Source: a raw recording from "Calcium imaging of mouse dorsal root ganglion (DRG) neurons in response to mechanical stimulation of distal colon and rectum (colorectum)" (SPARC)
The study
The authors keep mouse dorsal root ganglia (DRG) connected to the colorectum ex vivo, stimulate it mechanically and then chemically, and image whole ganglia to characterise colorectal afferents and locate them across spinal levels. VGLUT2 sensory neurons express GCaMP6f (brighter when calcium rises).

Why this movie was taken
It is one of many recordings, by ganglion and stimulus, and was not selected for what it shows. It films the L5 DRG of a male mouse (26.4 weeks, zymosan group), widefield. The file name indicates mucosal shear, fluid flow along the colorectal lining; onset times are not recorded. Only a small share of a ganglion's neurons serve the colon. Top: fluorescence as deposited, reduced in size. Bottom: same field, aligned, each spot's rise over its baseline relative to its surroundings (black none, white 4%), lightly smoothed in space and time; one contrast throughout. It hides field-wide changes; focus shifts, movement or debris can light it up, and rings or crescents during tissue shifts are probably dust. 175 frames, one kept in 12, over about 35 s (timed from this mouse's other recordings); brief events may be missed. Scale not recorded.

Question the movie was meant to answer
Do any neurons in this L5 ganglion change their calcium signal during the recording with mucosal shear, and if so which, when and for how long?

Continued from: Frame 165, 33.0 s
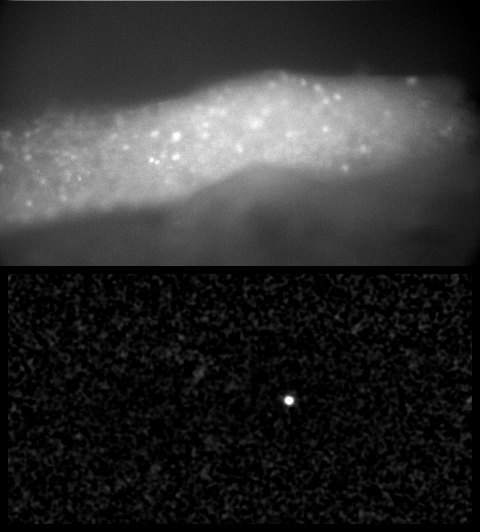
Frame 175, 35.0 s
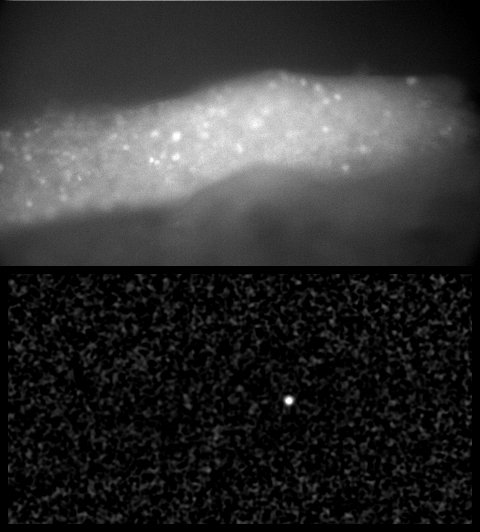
The second neuron pauses or slows its firing, then fires again, so its calcium falls and rises once more before the recording ends. Its signal declines from about 8% at 33.0 s to about 2.6% at 34.4 s, roughly a quarter of its peak. This fall is slower than the earlier neuron's, which suggests a heavier calcium load to clear or a few spikes continuing. It then brightens by 34.6 s and is back at 6-7% by 34.8-35.0 s, in the same place, as a new burst would produce. Noise is higher across the whole last frame, probably from less smoothing at the end, but the recovery far exceeds it.

This decay and re-firing strengthen the case for repeated bursts over one steady discharge. The marginal streaks stay faint and do not follow this rhythm.

The movie therefore shows one brief probable responder near 10 s and one neuron active from 30.2 s for at least 4.8 s, its end unseen. Waxing and waning shear could drive such bursts, as could spontaneous firing; without stimulus times, neither cell can be called a colorectal afferent.

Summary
L5 DRG somata send axons to peripheral targets and the spinal cord. Shear can open mechanically gated channels in colorectal endings; spikes reaching the soma then admit calcium, and GCaMP6f brightens until firing stops and pumps clear it. Here almost all visible VGLUT2 neurons stayed without detectable transients. One neuron near the margin of the wider half fired briefly: it appeared at 9.9 s, stepped up to about 5.5% at 10.3 s, decayed with a time constant near 0.3 s and was lost by 11.3 s, fitting two or more spikes. A second, deeper inside that half, was absent at 30.0 s and raised by 30.2 s; it jumped at 31.0 s, reached about 10% at 32.2 s, rose again at 32.8 s, fell to a remnant at 34.4 s and recovered by 34.8 s, suggesting repeated bursts. A third spot, about 1% at 24.3-24.9 s, is only a weak candidate. A small spot among crowded somata faded from about 17.5 to 21.3 s. The ganglion rocked slightly from about 5 to 28.5 s; the 6-9 s arcs and most returns of the marginal streaks go with that movement or with overlying material, not calcium.

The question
Partly answered. Yes, calcium changed in two neurons. The stronger, inside the wider half, was active from 30.2 s to the end, at least 4.8 s, with dips at 31.8, 32.6 and 34.4 s. The marginal neuron was raised for about 1 to 1.4 s (9.9 to about 11 s). No group of neurons responded together. Whether shear caused either response is not answered, and other evidence leans against it. The marginal neuron also fires in this ganglion's other shear recording (near 17, 26 and 28 s) and in one distension recording (near 14, 24, 28 and 33-35 s), but not in another, which suggests sporadic or non-specific activity. The second neuron is silent in all three and starts after the rocking ends. In a published study of this preparation only 7 of 791 colorectal afferents lay in L5, and all were high-threshold distension cells, none shear-sensitive (PMC6513768). Sampling and smoothing could hide weak or very brief responses.

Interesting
1. The second neuron's calcium rose, fell and recovered several times within five seconds, at first about every 0.8 to 1 s. It may burst intrinsically, perhaps helped by zymosan (spontaneous DRG transients are visible in inflamed mice, PMC11017743), or fire as flow stops. I am confident of the fluctuation, not its cause. Analyse every frame with logged flow, repeat shear and no-flow trials, and compare untreated mice.

2. Both responders were inconspicuous at rest, while the brightest somata showed no transients. Resting brightness may reflect indicator level, depth or cell health rather than excitability. With two cells this is tentative, and bright cells may simply serve other targets. Electrical stimulation of the spinal nerve, then colonic nerve, would test which cells can respond and which serve the colon.

3. The small spot among crowded somata held steady, then dimmed over about four seconds and stayed dim. It is about half a soma's width and its neighbours did not change, so bleaching or focus drift fits poorly; a granule or speck that moved or dimmed is likelier than falling calcium in a whole soma. Confidence is low. Longer baselines, a calcium-independent reference dye and confocal imaging would separate these.

